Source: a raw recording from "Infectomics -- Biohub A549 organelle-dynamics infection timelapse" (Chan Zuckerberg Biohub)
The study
Live A549 human lung adenocarcinoma cells carrying fluorescent reporters are imaged over time on a combined label-free and light-sheet microscope. With this marker, 45 fields (five wells) received dengue virus at MOI 5 and 9 fields (one well) were uninfected controls.

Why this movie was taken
It is one of many fields collected to follow organelle and reporter dynamics during infection; nobody chose it for what it shows, and it may be uneventful. Left panel, fluorescence: green = G3BP1, a cytosolic protein that gathers in stress granules; magenta = pAL40, a viral infection reporter. From general knowledge, not the record, such sensors are anchored in the endoplasmic reticulum and move into the nucleus once cut by the viral protease. Right panel: label-free phase of the same field, one plane. 67 frames, 30 min apart, 5 to 38 h after infection (taking the archive's hours post perturbation as the first frame); 0.227 µm per pixel. Fluorescence is a projection that may not span the whole cell depth, at fixed contrast with gamma 0.7; bright parts can saturate. Bleaching, drift and focus are uncorrected. Fields of one well may overlap.

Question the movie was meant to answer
Do the distributions of G3BP1 and the infection reporter, and the cells' shape, change over time after dengue virus is added, and if so, when and in which cells?

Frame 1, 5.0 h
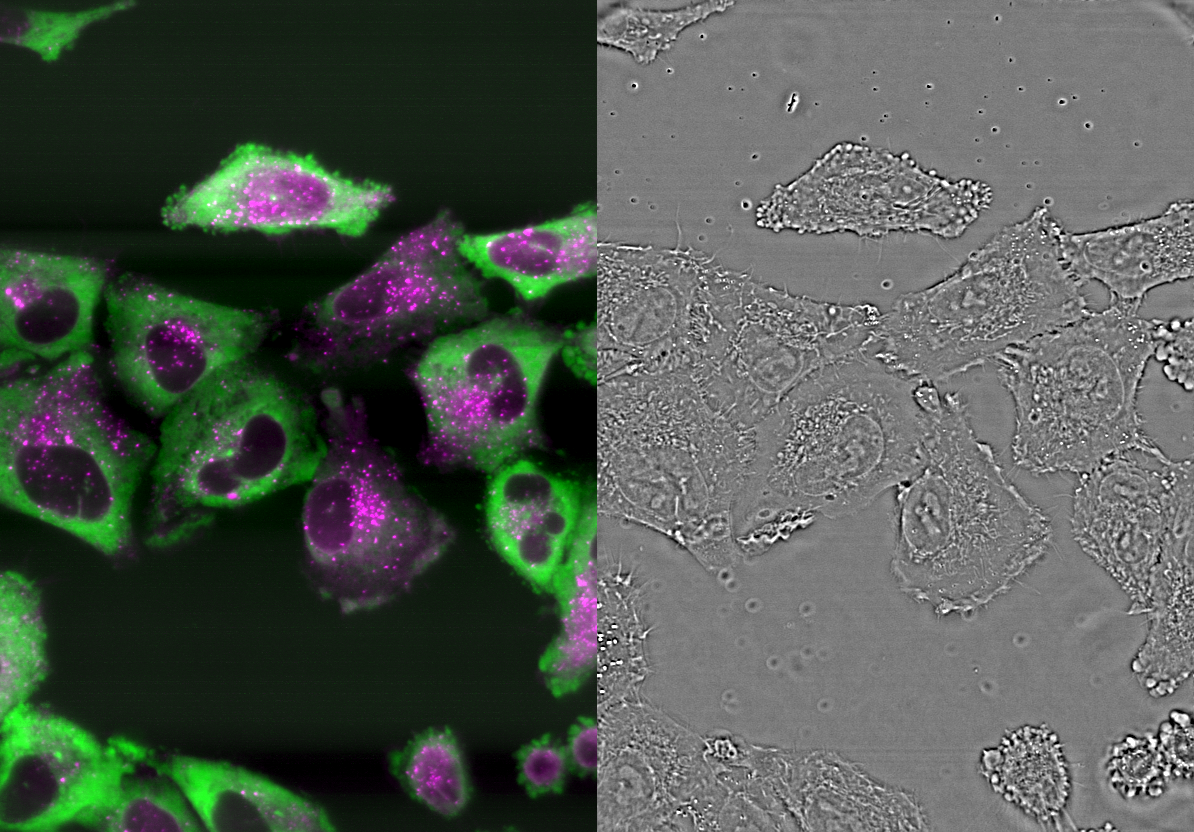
These A549 lung epithelial cells, from a well given dengue virus at MOI 5, carry two reporters that follow different sides of the infection. G3BP1 is an RNA-binding protein that normally stays dispersed in the cytosol. When stress stalls translation, it condenses with untranslated mRNA into granules, a response that flaviviruses often blunt in other studies. Dengue translates and replicates its RNA on ER membranes, and pAL40 presumably sits there until the viral protease frees it to enter the nucleus.

At 5 h most cells are spread and attached, and G3BP1 fills their cytoplasm smoothly, leaves the nuclei dark, and forms no clear stress granules. Two cells express little G3BP1, so cells must be compared with their own baseline. pAL40 lies mainly in puncta clustered beside the nuclei, perhaps reporter aggregates or endolysosomal deposits rather than a smooth ER network, and most nuclei hold little of it.

The isolated, heavily blebbed cell and the small rounded cells already differ: their nuclear regions show more diffuse pAL40. Similar blebbed cells with a pAL40 haze over the nucleus are present in uninfected control fields at this hour, so high expression or overlying cytoplasm in the projection explains this better than protease cleavage. Two cells have paired or deeply lobed nuclei, a feature common in cancer lines.

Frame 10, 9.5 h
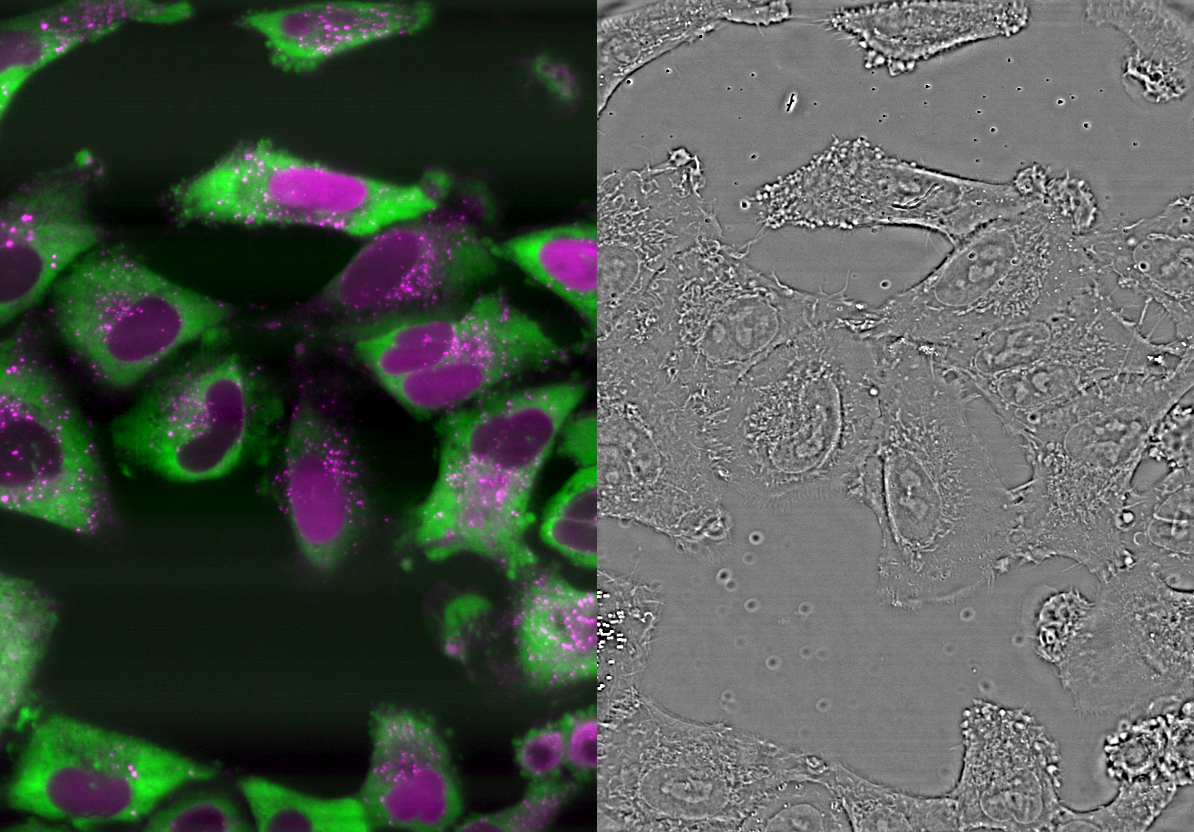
Cells across the field are moving pAL40 into their nuclei, the change expected if dengue protease is now cutting the reporter off the ER. The isolated blebbed cell and a neighbour at the cluster's edge brighten first, from about 8 h. A low-G3BP1 cell follows between 8 and 9.5 h, its nucleus filling evenly. The cell with the lobed nucleus stays dark, so onset differs between cells, perhaps with viral dose or reporter level. Uninfected control nuclei stay dark at this age, even in blebbed cells, so infection explains the steady rise better than stress-related leakage does.

G3BP1 stays diffuse, with no clear stress granules, so viral protein production is probably starting without a visible granule response.

One cell rounds up by 7 h, loses its G3BP1-free nucleus, then respreads with two nuclei inside one outline. This is probably mitosis with failed or incomplete cytokinesis. Envelope breakdown could also have let pAL40 into its nuclei, so it is weaker evidence of infection.

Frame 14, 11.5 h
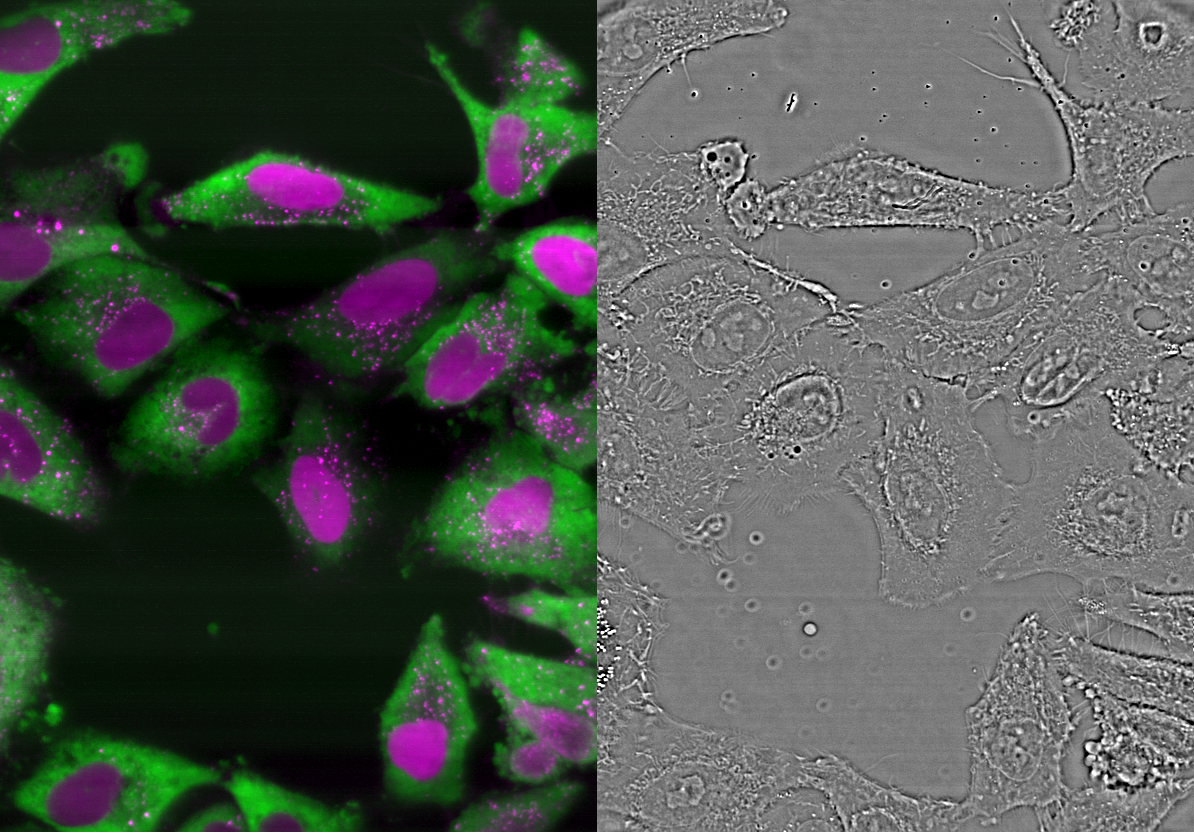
Nuclear pAL40 import is spreading to almost every cell in the cluster, as expected if dengue protease is now active in most of them, with onset and speed differing between cells. A neighbour of the binucleate cell changes fastest: its nucleus is dark at 9.5 h and bright by 11 h, while the pAL40 haze beside it fades, consistent with reporter moving from ER to nucleus. The lobed-nucleus cell, dark until now, brightens weakly, so it was late rather than unresponsive. Both nuclei of the binucleate cell also rise together, well after division, which makes envelope breakdown a less sufficient explanation.

Nuclei still exclude G3BP1, so the envelopes are probably intact and import is selective. Stress granules remain absent. Nearly universal entry fits MOI 5. In uninfected control fields nuclei stay dark over the same hours, which argues against slow reporter accumulation or spontaneous leakage.

The blebbed cell smooths into a spindle, as does another near the lower cells, while a third crawls to the cluster, trailing thin retraction fibres. These infected-looking cells still control their cortex and adhesion, which argues against early death.

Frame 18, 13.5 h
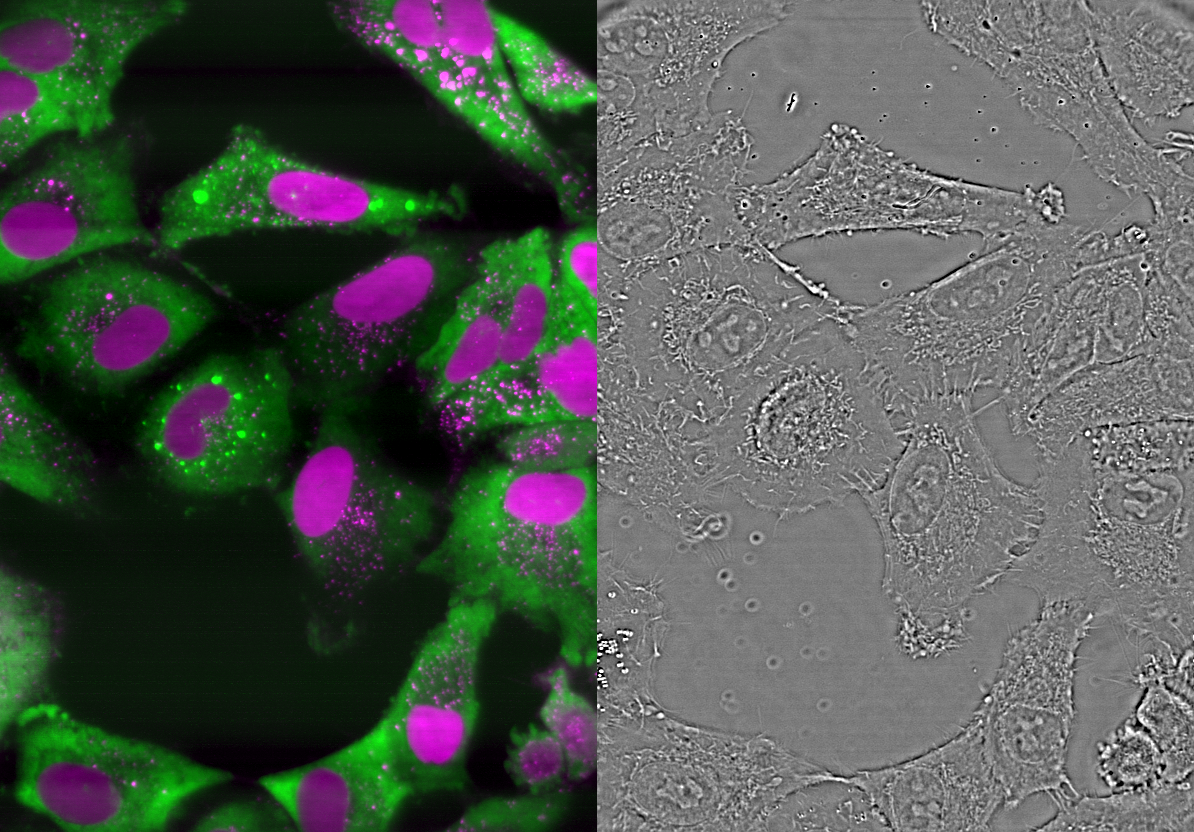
Two cells now condense G3BP1 into cytoplasmic granules, the first clear sign here of a stress-granule response, so my earlier picture of infection without visible granules no longer holds for them. The cell with the indented nucleus forms many fine foci by 12.5 h while its diffuse G3BP1 falls, as expected if protein is drawn from the cytosol. The formerly blebbed spindle cell follows by 13 h. By 13.5 h the indented cell holds fewer, rounder granules, suggesting liquid-like fusion or dissolution of the smaller ones, while the spindle cell keeps a few large granules beside both ends of its nucleus among smaller ones.

Viral double-stranded RNA activating PKR, or ER stress activating PERK, could stall translation this way, though high G3BP1 expression alone lowers the threshold.

Granules do not simply track pAL40: the spindle cell's nucleus is bright, the indented one is weak, and bright-nucleus neighbours keep G3BP1 diffuse. Nuclear pAL40 still rises in several cells, including the central low-G3BP1 cell. The spindle cell keeps extending ruffles, so its stress is not yet lethal.

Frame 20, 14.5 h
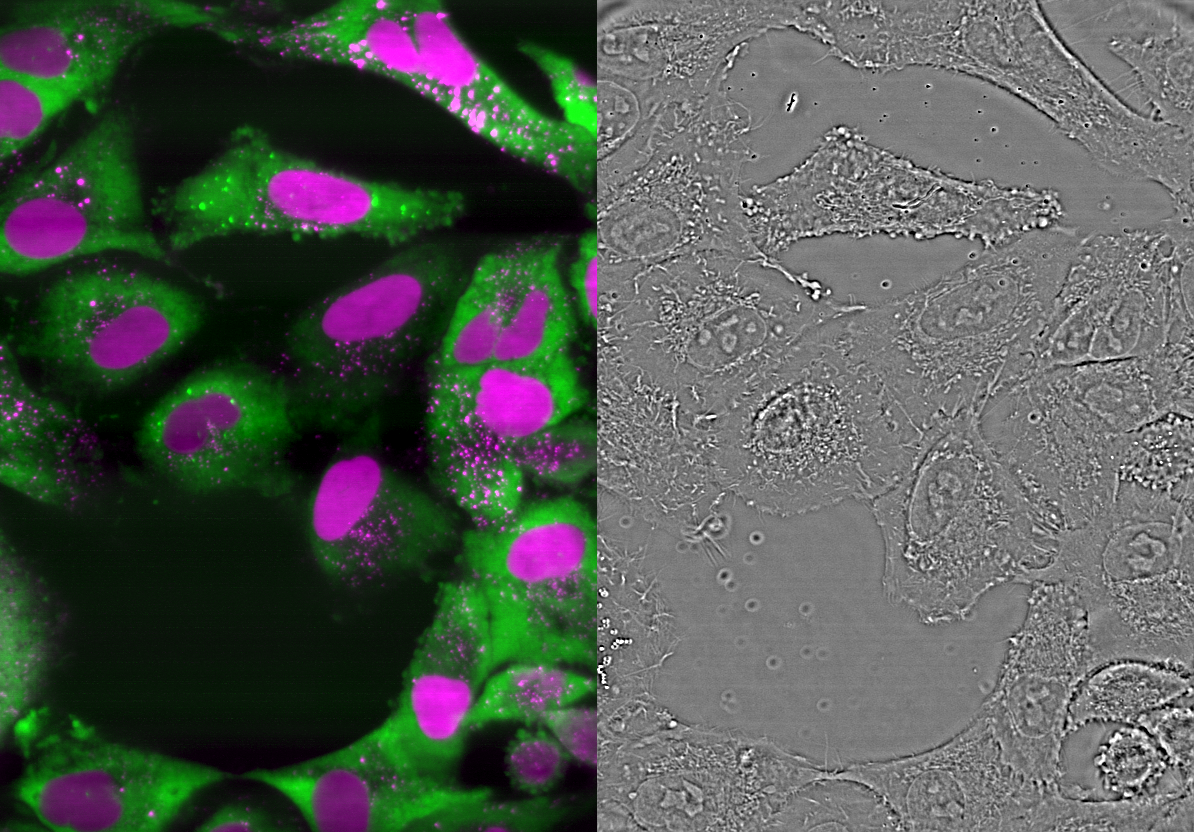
The two stressed cells now diverge. The indented-nucleus cell dissolves its G3BP1 granules, so its response was a pulse of about two hours rather than a commitment to shutdown: it loses most by 14 h and keeps only a few small foci at 14.5 h, while its G3BP1 looks more evenly cytosolic. This favours dissolution over fusion as the fate of its earlier granules. The spindle cell holds its largest granules until 14 h, then replaces them with smaller ones but remains well populated with foci at 14.5 h, so its translational stress persists.

In the indented cell translation has probably restarted, perhaps because induced GADD34 helps phosphatase PP1 reverse eIF2α phosphorylation; hepatitis C-infected cells cycle granules this way. Viral suppression could look the same.

Nuclear pAL40 persists, still weak in the indented cell, so granule loss brings no obvious import burst. Motility continues: the central low-G3BP1 cell retracts its trailing process, a bright-nucleus neighbour slides beneath the binucleate cell, and an upper cell extends across the gap.

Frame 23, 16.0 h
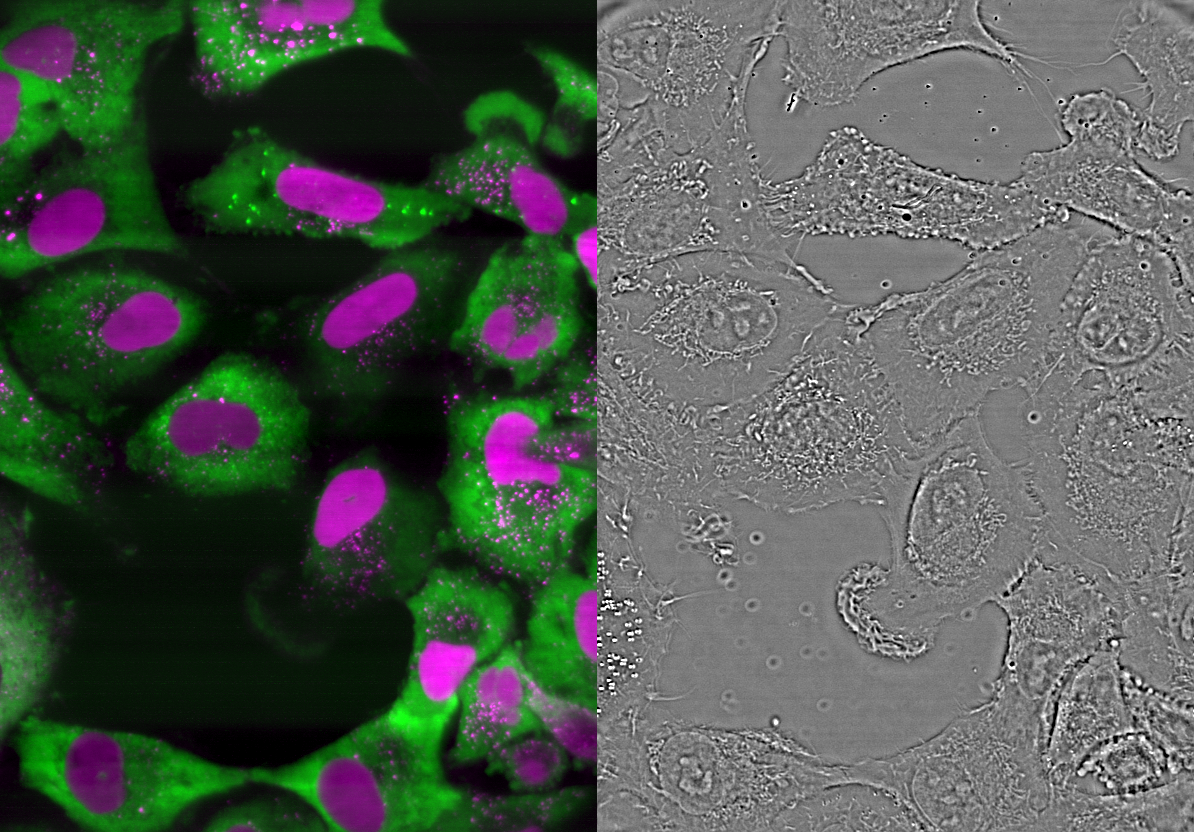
The two stress-granule cells stay on separate paths. The indented-nucleus cell clears nearly all its granules by 16 h and regains bright, mostly even cytosolic G3BP1 while it spreads, as expected if translation has recovered. The spindle cell keeps its granules throughout, clustered beside both ends of its nucleus from 15.5 h. Sustained eIF2α phosphorylation or coalescence of smaller granules could explain this; the interval cannot separate them. Its nucleus holds more pAL40 than the indented cell's, which would fit a heavier viral load, but equally bright neighbours still lack granules.

Nuclear pAL40 otherwise changes little. The bright nucleus below the binucleate cell bends into a C around a neighbour's intruding process, probably pushed by it, yet retains its reporter. The binucleate cell's nuclei now look three-lobed, perhaps folded or fragmented. The lower low-G3BP1 cell throws a ruffling, curved lamella into the gap, and a newcomer reaches the spindle cell, so motility persists.

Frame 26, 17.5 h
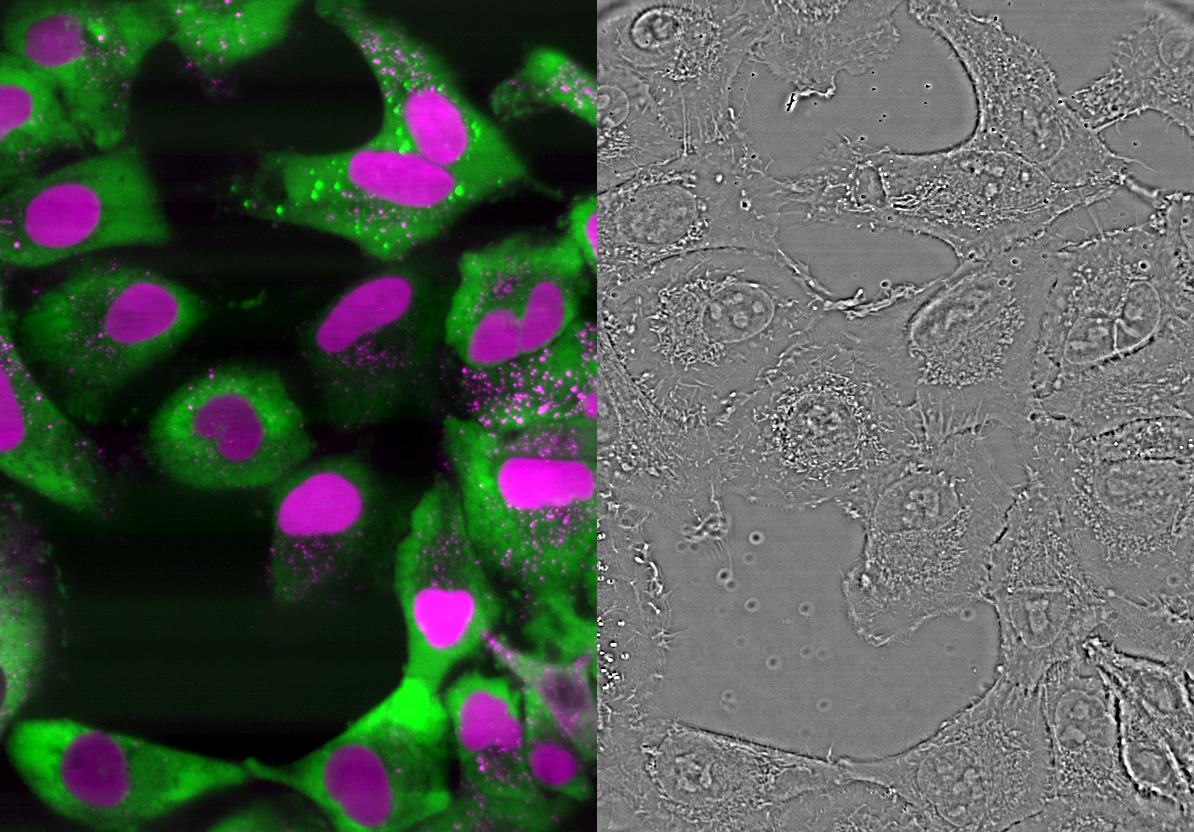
The stress-granule response is now spreading to more cells. The spindle cell keeps its G3BP1 granules, some of them larger, so its translational stress is sustained. The newcomer beside it, which had only a few foci at 16 h, gathers many around its nucleus by 17 h. Both nuclei are strongly pAL40-positive, which fits advanced infection, though equally bright neighbours remain granule-free. The two cells now abut so closely that their G3BP1 merges; overlap is likely, and fusion is unproven. An upper-left cell forms foci around its nucleus at 16.5 and 17 h and has cleared nearly all by 17.5 h, a pulse of about an hour that leaves one G3BP1 patch beside the nucleus. The indented-nucleus cell stays recovered.

The bent nucleus straightens into a block without losing pAL40, so its deformation was elastic and reversible. The binucleate cell's nuclei separate into two clear lobes, so folding or overlap explains the earlier three-lobed look better than fragmentation. The lower low-G3BP1 cell replaces its curled ruffle with a flatter lamella, so adhesion and actin dynamics remain active.

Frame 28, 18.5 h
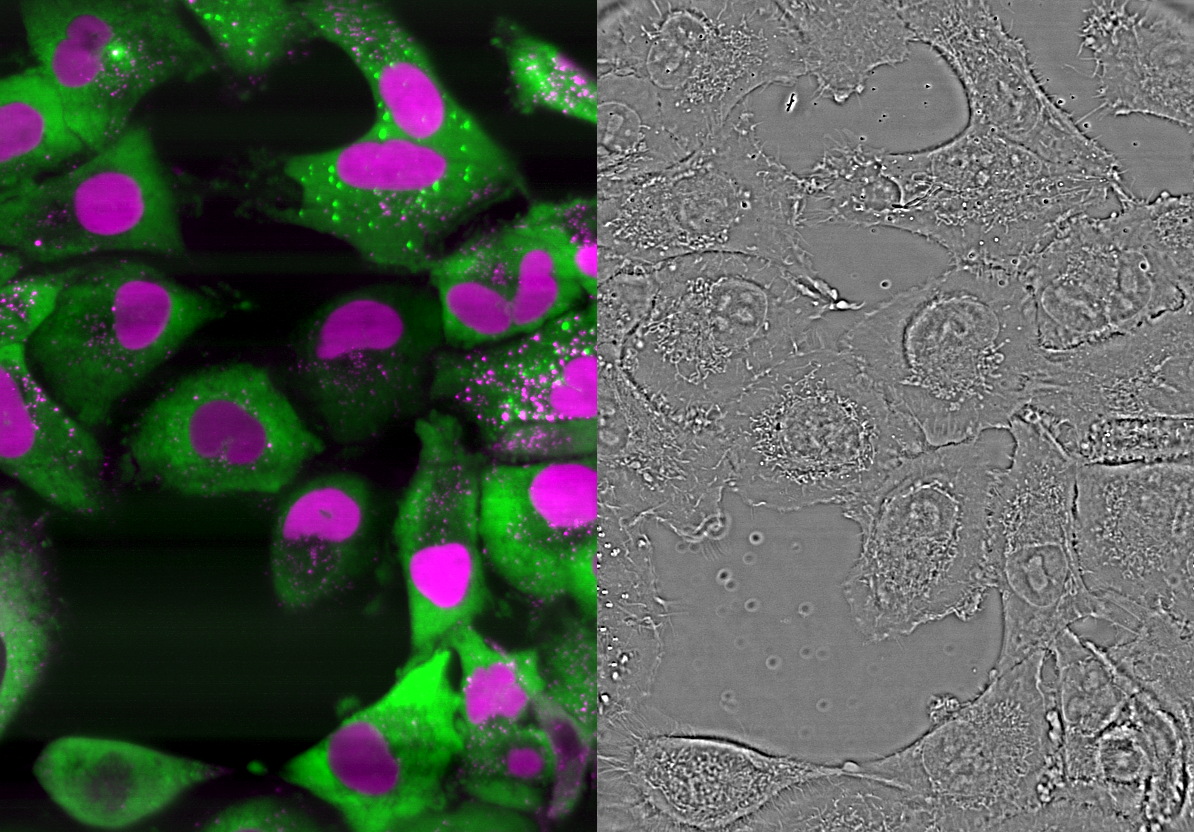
The lower-edge cell at the gap has lost its nuclear pAL40 compartment within half an hour: its nucleus is evenly filled at 18 h, then a dark, blurred area at 18.5 h. Its cytoplasm takes on a more mixed pAL40–G3BP1 signal, nucleoli are no longer distinct in phase, and the cell draws in to a compact spindle. This best fits mitotic envelope breakdown, with chromatin still partly excluding G3BP1. Because its G3BP1 also dims, leakage through a ruptured plasma membrane remains possible; rounding and division, or failure to respread, would separate them.

The stress response widens elsewhere. The spindle cell and newcomer keep many granules, a cell at the top edge that was granule-free at 17.5 h has clear foci at 18 and 18.5 h, and the puncta-rich cell below the binucleate one gains some. The upper-left cell that pulsed at 17 h now holds one bright G3BP1 cluster beside its newly indented nucleus; its core also carries pAL40, so an aggregate is as likely as a stress granule. The indented-nucleus cell stays recovered.

